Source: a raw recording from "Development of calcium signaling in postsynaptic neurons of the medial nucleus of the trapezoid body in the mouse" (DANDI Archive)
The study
The authors image calcium in neurons of the medial nucleus of the trapezoid body (MNTB), an auditory brainstem relay driven by the calyx of Held. Slices come from mice aged one day to three weeks, spanning hearing onset at about day 12. Receptor agonists or trains of electrical stimuli are given, to ask how calcium signalling through transmitter receptors changes with age.

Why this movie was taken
It is one of many recordings, not chosen for what it shows, and may be uneventful. The slice is from a postnatal day 7 mouse (sex unknown); DHPG, an agonist of group I metabotropic glutamate receptors, is applied at an unrecorded time and dose. Widefield GCaMP fluorescence brightens as calcium rises; how GCaMP is expressed is not stated. Left: fluorescence, fixed contrast, not bleach-corrected. Right: smoothed change from the first 40 s, roughly bleach-corrected (dark grey none, black -8.3%, white +24.9%). Paired light and dark edges there suggest tissue movement, slowly darkening cells may be bleaching, and horizontal bands or uniform shifts may be optical. Motion is not corrected. The clip has 100 frames, 0 to 595.7 s, about 6 s apart (every second raw frame, pixels binned 4x4). Scale not recorded; orientation may be rotated or mirrored.

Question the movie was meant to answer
Does fluorescence in MNTB cells change during the DHPG recording at this age, and if so, when, where and in how many cells?

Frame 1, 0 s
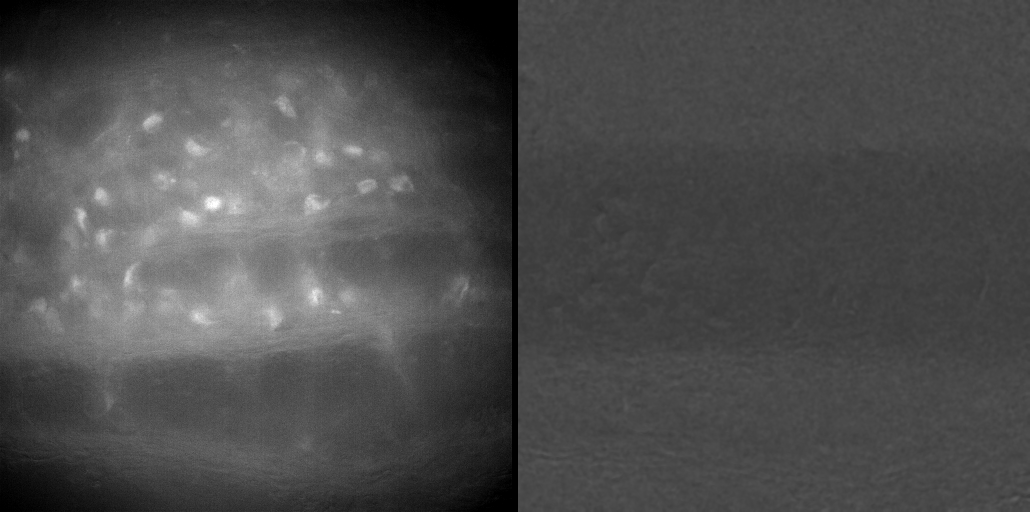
This slice holds the MNTB, where principal neurons with compact, rounded bodies each normally receive one giant glutamatergic terminal, the calyx of Held, and relay its spikes as glycinergic inhibition to other auditory nuclei. Roughly 25 to 30 GCaMP-bright bodies are scattered through the hazy tissue, and the streaks sweeping between and below them are probably trapezoid body axon bundles, which bring in the input. Some bodies look like crescents or rims around a dimmer centre, as expected if GCaMP stays out of the nucleus, though a labelled calyx or glial cell could look similar.

At postnatal day 7 the ear canal is still closed, and in other work this circuit is driven by spontaneous cochlear bursts; a slice has lost that drive. DHPG bypasses the synapse and activates mGluR1 and mGluR5, whose Gq signalling makes IP3 and releases calcium from the endoplasmic reticulum, often with added entry through the plasma membrane. The recording tests whether these cells still have that pathway at this age.

For now the cells sit at baseline: the change map is nearly flat, with no cell-shaped rise. The brightest bodies may hold more GCaMP or more resting calcium; one frame cannot separate these.

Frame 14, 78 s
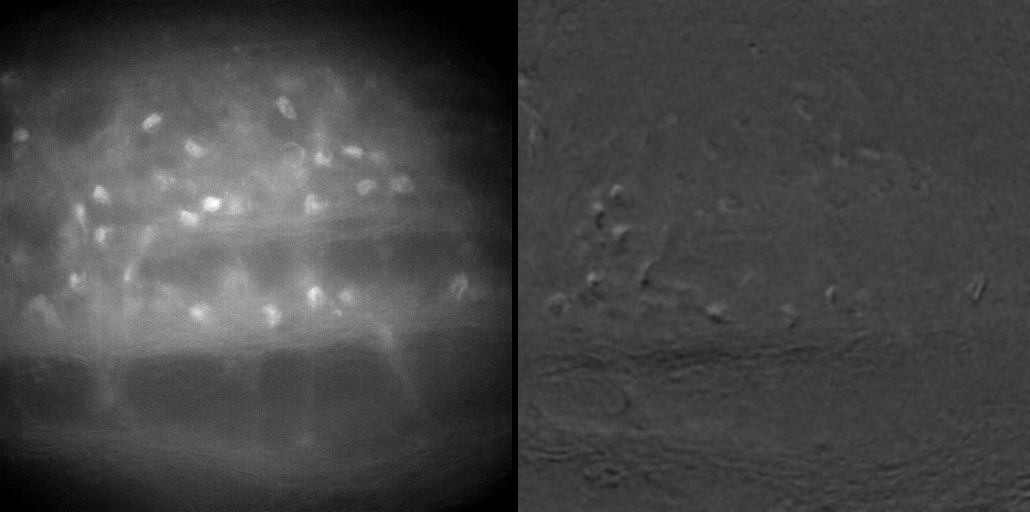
The MNTB cells show no convincing calcium rise yet; the slice itself is slowly shifting. From about 24 to 36 s onward, cell bodies on one flank of the nucleus and along its fibre-bordered edge gain a light side paired with a dark one, mostly facing the same way. The trapezoid bundles, which contain no cell bodies, develop similar light and dark striping. IP3-driven release should instead brighten whole somata, often within seconds, without displacing neighbouring axons. The edges strengthen gradually to 78 s and are weaker elsewhere in the nucleus, so the tissue is probably settling, tilting or swelling in the bath flow. The broad brightening at 66 s is gone by 78 s and ignores cell boundaries, so it is probably optical.

Several crescents now look softer and rounder, so those shapes partly reflected focal plane and are weaker evidence for an unlabelled nucleus. DHPG may not have arrived, or a response may be too small to separate from this movement.

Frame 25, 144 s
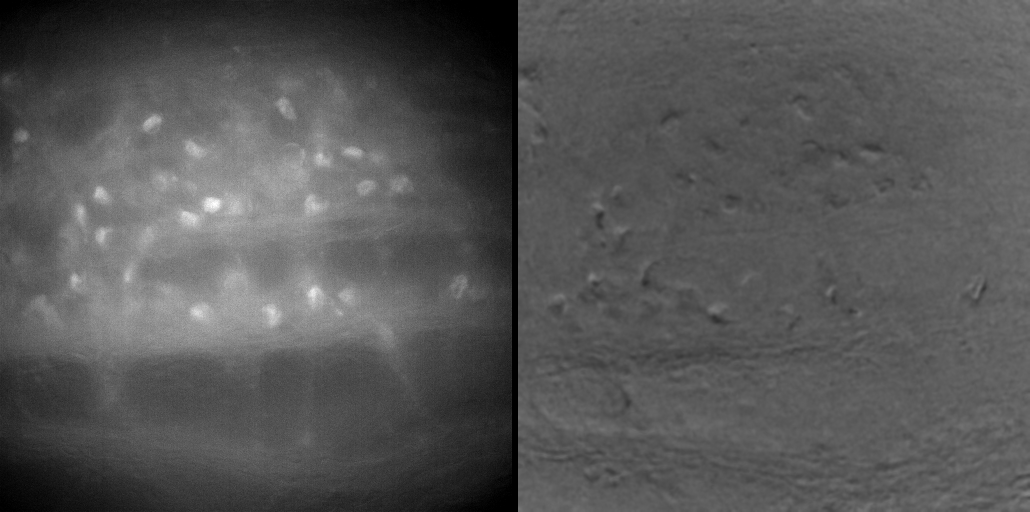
The MNTB neurons still show no convincing calcium rise up to 144 s: no soma brightens as a whole and stays bright, and there is no wave from cell to cell. A large, sustained release from stores has therefore not occurred so far, though brief transients could fall between samples.

The slice keeps deforming. Paired light and dark edges, first strongest on one flank, become clearer from about 102 s around somata deeper in the nucleus and toward the opposite side, while the flank stops moving and starts to creep back. The tissue is probably still settling or swelling unevenly, with some change in focus.

Two kinds of brightening need separating. Those at 96 and 120 s last one sample and run as straight bands that leave the central part of the field unchanged, so they are an illumination or camera effect. At 144 s something different begins: somata, fibres and cell-poor tissue all lighten together, by roughly 3% on the change map. It favours no cell, so a layer of added light, for example from incoming solution, is likelier than synchronized calcium entry, though one sample cannot decide.

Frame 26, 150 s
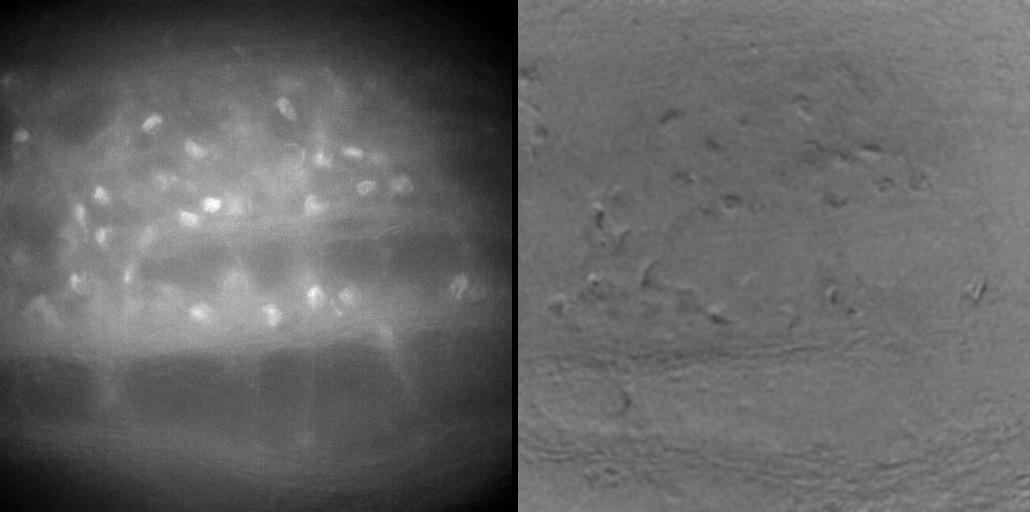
The MNTB neurons still show no distinct calcium response: over these six seconds no soma brightens as a whole above its surroundings, and the paired light and dark edges on individual cells keep almost the same shape and strength. The slice therefore moved little in this interval, so new displacement is unlikely to be hiding a large somatic rise.

The brightening that began at 144 s has about doubled and now covers nucleus, fibre bundles and cell-poor tissue alike. Somata and the tissue just around them gain the same amount of light, so the cells do not stand out further. The change map makes the gain look larger in dim tissue only because the same light is divided by a smaller baseline. Calcium released through mGluR1 or mGluR5 should instead raise GCaMP most where GCaMP is abundant. Added light over the whole slice is therefore likelier, perhaps from solution entering the bath. A diffuse signal from unresolved glia or fine processes cannot be fully excluded, but the pattern gives it little support.

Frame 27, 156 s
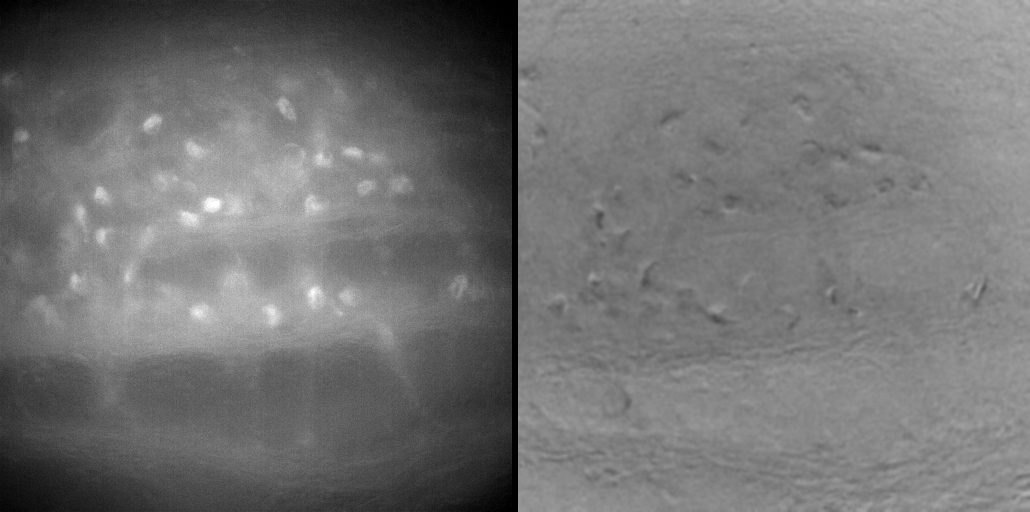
The MNTB neurons still show no distinct calcium rise at 156 s. The somata keep their shapes and positions, none brightens as a whole above its surroundings, and the paired edges around them barely change, so the slice is nearly still over this interval.

The field-wide brightening has grown for another interval, to about 7% in the cell-rich nucleus and 10% in the dim margins. Its build-up since 138 to 144 s is slow enough for an mGluR1/5 response, but its distribution argues against one: store release should make responsive cells stand out, yet somata gain little more light than the tissue beside them. A roughly even layer of added light would give this pattern, because it is a larger fraction of a dim baseline. Solution entering the bath is a plausible source, through its own fluorescence or a changed bath level. If that solution carries DHPG, the drug is only now reaching the slice, but nothing here proves it. The added light lowers contrast on the change map and could hide a small somatic rise.

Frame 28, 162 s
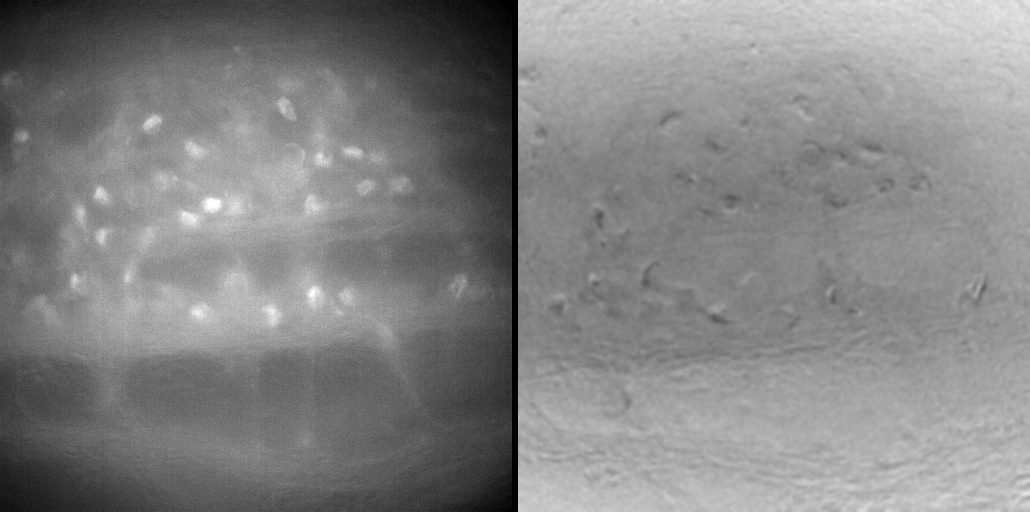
The MNTB neurons still show no distinct calcium response at 162 s. The labelled somata keep their shapes and places, and none clearly brightens as a whole above its surroundings. The paired edges around them are almost unchanged, so the slice again moved little.

Two changes are superimposed. The field-wide brightening keeps growing, reaching about 8 to 9% in the cell-rich nucleus. On top of it, a sudden extra gain appears at two opposite margins of the field as straight bands that cross fibre bundles and cell-poor tissue alike. Those bands repeat the brief episodes seen earlier and reflect illumination or camera readout, so the nucleus is spared because of where it lies in the field, not because of its cells. Group I receptors on glia or fine processes outside the nucleus would not respond along a straight line.

The slower, shared gain is best explained by light added to the whole slice, probably with solution entering the bath. Because the change map is relative, the somata's darker look there is not evidence that their calcium is falling.

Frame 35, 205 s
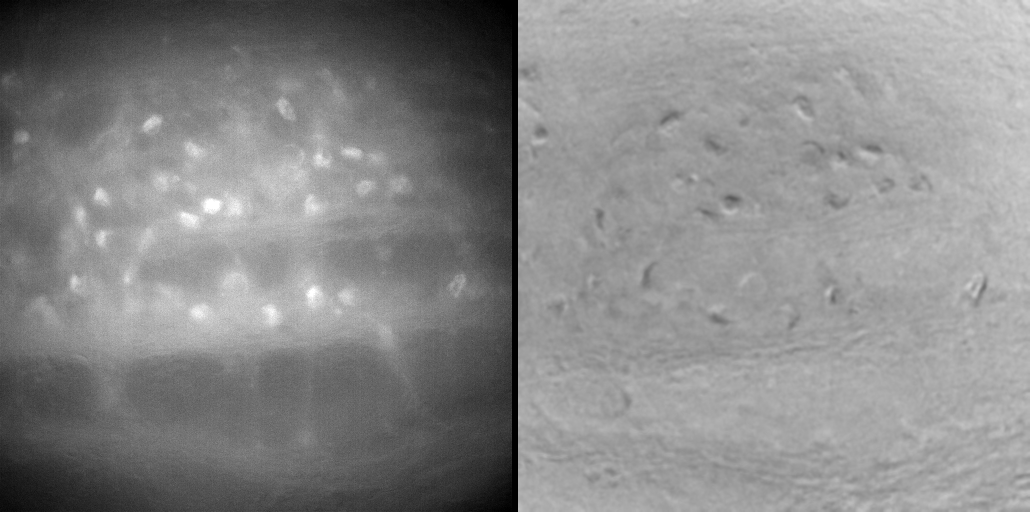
Most MNTB neurons show no calcium response by 205 s, even though the whole slice has become steadily brighter. Only the extra bands at the margins end by 174 s; the shared brightening continues and levels off near 12% in the nucleus. It is no cell-selective response: from 132 to 180 s somata and the tissue just around them gain the same light, so the somata stand out no more than before. Added light, probably from solution filling the bath, explains this better than GCaMP. If it marks the drug's arrival, DHPG is now present, but that is a guess.

One soma is a possible exception. A dim body beside the brightest cell, at the fibre-bordered edge of the nucleus, starts to stand out at about 162 s and by 205 s exceeds its surroundings by some 40% more than before. A slow mGluR1/5-driven rise would look like this, but a small depth shift could too.

The slice is still moving. Paired edges weaken around somata on the flank that moved first because that flank returns toward its starting place, while deeper somata keep drifting and their edges persist.

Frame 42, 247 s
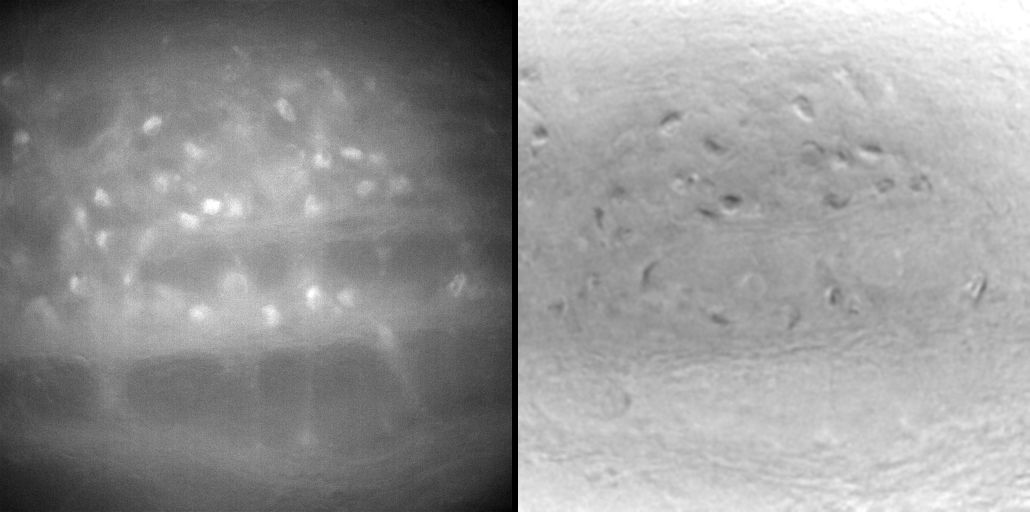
Most MNTB neurons remain without a visible calcium response through 247 s, on a bright plateau that now looks stable. From 205 to 241 s the whole slice sits about 12 to 13% above its early level on the change map, with cells, fibres and cell-poor tissue raised together. No soma clearly brightens as a whole on the map. A strong, lasting store release through mGluR1/5 in many cells should have lifted somata above this even layer; a weak rise, or one in fine processes, might not show. The slice drifts slowly rather than staying still, so paired edges keep strengthening around deeper somata.

The dim soma beside the brightest cell keeps gaining and now exceeds its surroundings by about half as much again as before 150 s. Its width hardly changes, which favours calcium over simple refocusing, but it remains one ambiguous cell.

At 247 s extra brightness appears at two opposite margins in one step. It forms straight bands that leave the central field unraised and ignore cells and fibres, so it is a brief illumination or camera effect, separate from the plateau and from any drug action.

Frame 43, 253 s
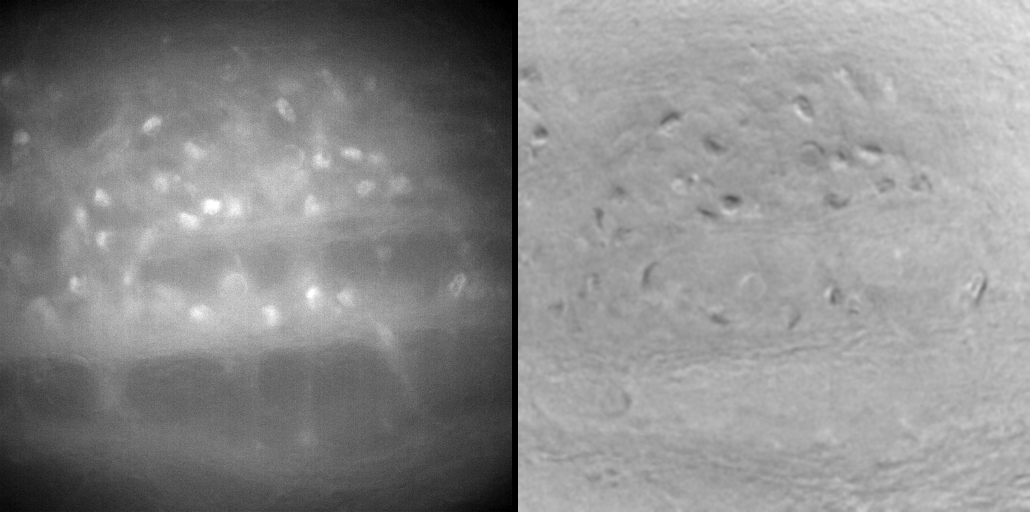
The MNTB neurons show no new calcium response at 253 s; only the extra brightness at the margins has gone. It vanished within one 6 s interval from the same straight bands in which it had appeared, crossing fibre bundles and cell-poor tissue. GCaMP in cells responding through mGluR1/5 should brighten and fade with somata or processes, so this was a momentary illumination or camera effect and not calcium being cleared.

The field is even again but not back to baseline: nucleus, fibres and cell-poor tissue all stay about 13 to 16% above their early level. This plateau outlasts the brief bands, so the two have different causes. The somata keep the paired light and dark edges they had at 247 s, and the faint light rim on one large, pale rounded body is also unchanged. The slice therefore hardly moved over this interval, and the bands were not hiding a large somatic rise. The dim soma beside the brightest cell remains raised above its surroundings. A weak response elsewhere, or one confined to fine processes, remains possible.

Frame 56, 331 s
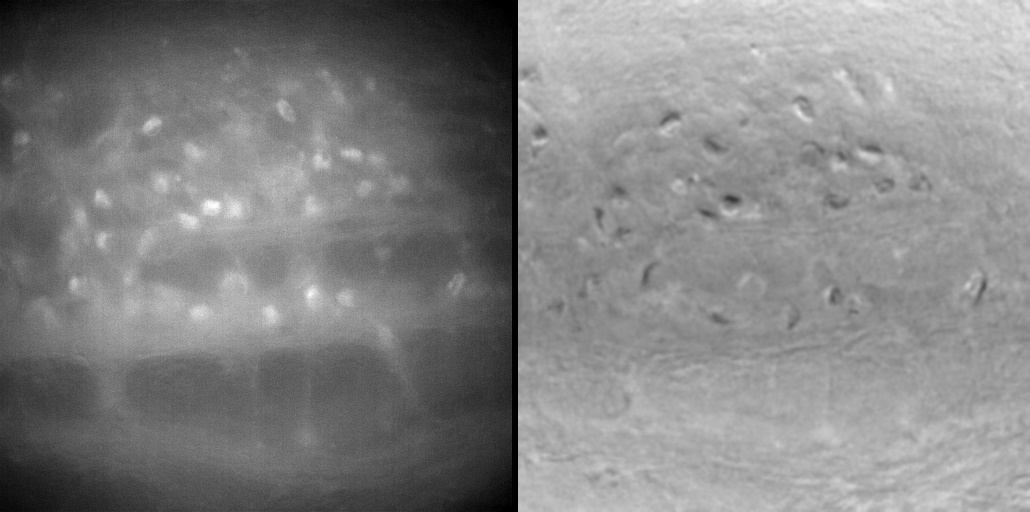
Most MNTB neurons still show no calcium response through 331 s, but one or two somata may have risen slowly. The dim body beside the brightest cell has gained gradually since about 162 s and now stands out by roughly two thirds more than before, with nearly constant width. Its bright neighbour lost brightness meanwhile, so a general gain in brightness does not explain it. A second soma deeper in the nucleus shows a smaller, slower gain. Slow mGluR1/5-driven calcium would fit, but the slice is drifting in depth and both remain tentative. No other soma brightens as a whole.

The bright plateau holds to 319 s and then starts to end. By 331 s nucleus and fibre zone have darkened together by about 2 to 3%, cells and axons alike, while straight bands briefly keep two margins light. Bleaching would be more gradual, and calcium clearance would follow cells. The shared fall is better explained by added light starting to leave, as if the bathing solution were being exchanged. If the solution contained DHPG, its exposure lasted about three minutes, but the record does not confirm this.

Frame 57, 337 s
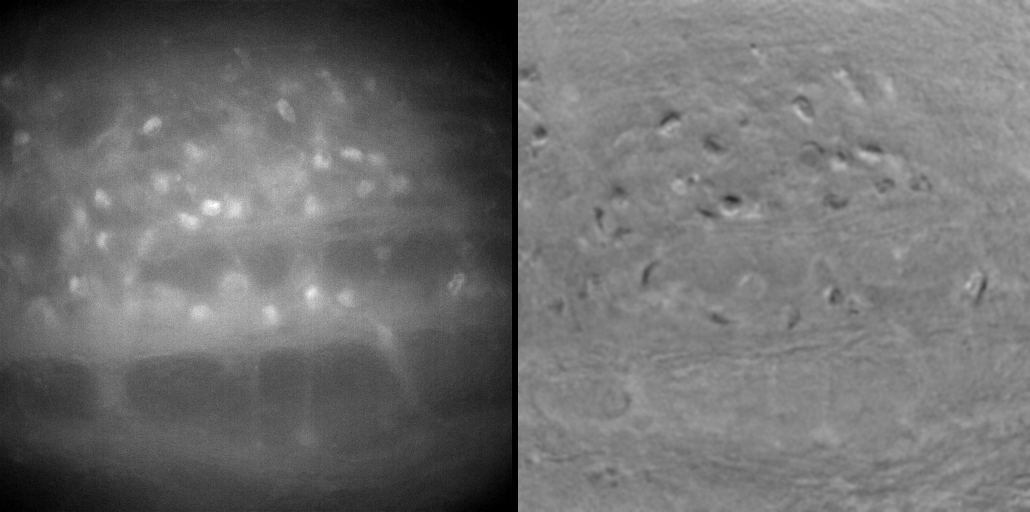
The MNTB neurons show no new calcium response at 337 s; the light shared by the whole slice is leaving. The nucleus falls from about 11 to 9% above baseline in six seconds, together with fibres and cell-poor tissue. The margins fall further because their brief straight bands also end. Labelled somata keep their shapes, places and paired edges, including the ring-like cell at the far flank and the large pale body. Clearance of mGluR1/5-released calcium should follow cells or processes, so washout of a fluorescent or otherwise brighter bathing solution is likelier, though still a guess.

The dim soma beside the brightest cell does not fall with this light: its excess over its surroundings is as high as at any earlier time. Its signal is therefore not simply the veil seen through that cell. Slow calcium clearance or a lasting focus offset could both keep it raised.

The change map is even but still well above its no-change grey, across fibre bundles as well as cells. This remaining offset could hide a small tissue-wide calcium rise, but not a strong cell-specific one.

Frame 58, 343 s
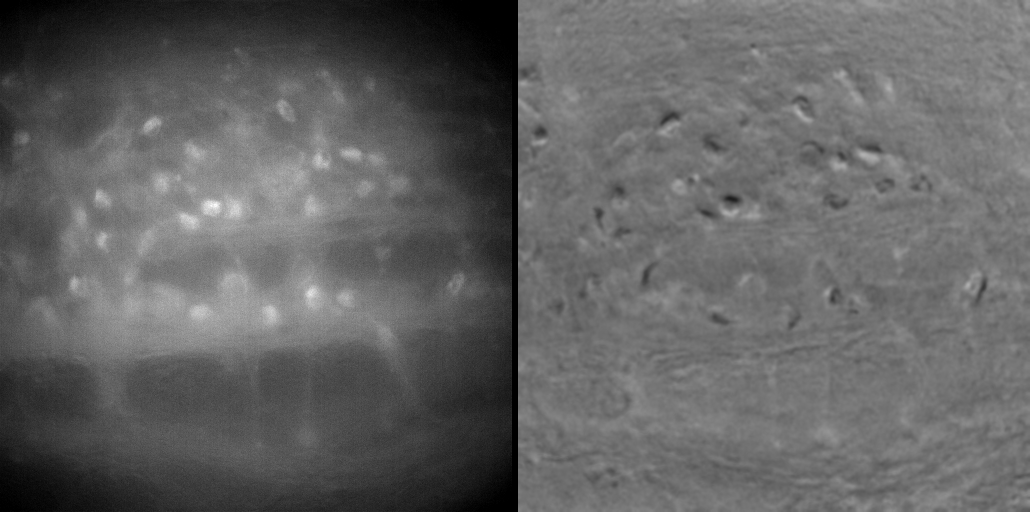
The MNTB neurons still show no new calcium response at 343 s; the shared light across the slice keeps falling. Nucleus, fibre bundles and cell-poor tissue all lose about 2 to 3% within 6 s, continuing the decline that began after 319 s. The somata keep their places and the same paired light and dark edges, including the ring-like cell at the far flank and the faint rounded body beside the upper cell cluster, so the slice barely moved.

Calcium clearance after an mGluR1/5 response should follow cells or their processes, so a smooth drop across axons and somata alike is probably loss of added light, as during solution exchange. It is also too fast for bleaching. The map is still about 6 to 8% above baseline, so a tissue-wide rise beneath the remaining light is not yet excluded, nor is a weak response in fine processes. The dim soma beside the brightest cell stays raised over its surroundings while they dim.

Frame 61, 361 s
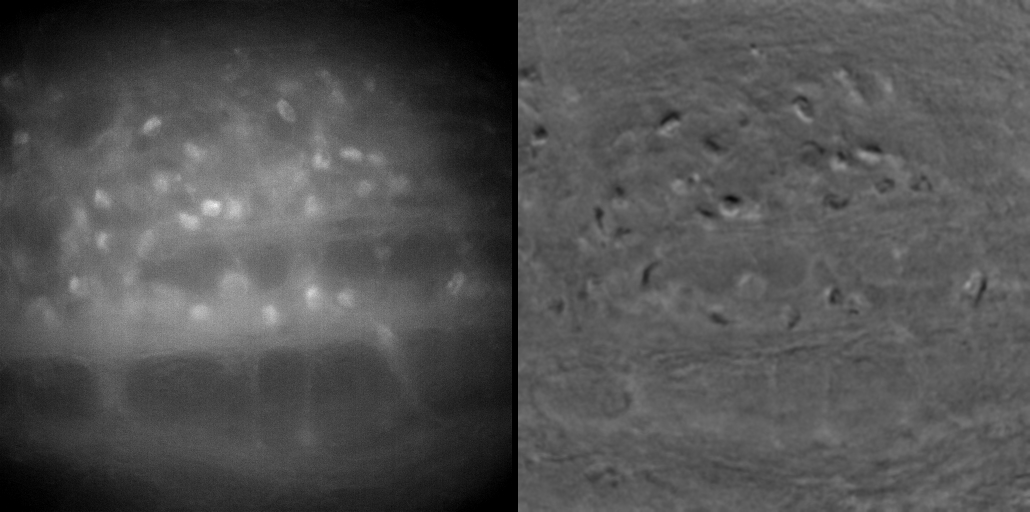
The MNTB neurons show no new calcium rise at 361 s; the whole slice keeps losing the light it gained earlier. The nucleus goes steadily from about 6% above baseline at 349 s to under 4% at 361 s. The lightening at the outer margins at 355 s is another brief pair of straight bands laid over this decline, an illumination or camera effect. Pumps clearing mGluR1/5-released calcium would dim responding cells or processes, not axons and cell-poor tissue alike, so washout of a brighter solution is a likelier cause.

One cell does change on its own. The dim soma beside the brightest cell, raised since about 162 s, loses some of its excess over its surroundings by 361 s. A fall that lags behind the shared light would suit slow calcium clearance after the agonist leaves, but a depth change could mimic it.

The other somata keep their places and paired edges, so the slice hardly moved. The large pale body below the upper fibre band shows a slightly fuller light rim, but this is faint and could be a small focus change. The present drop makes a sustained tissue-wide rise less likely, but not a weak response in fine processes.

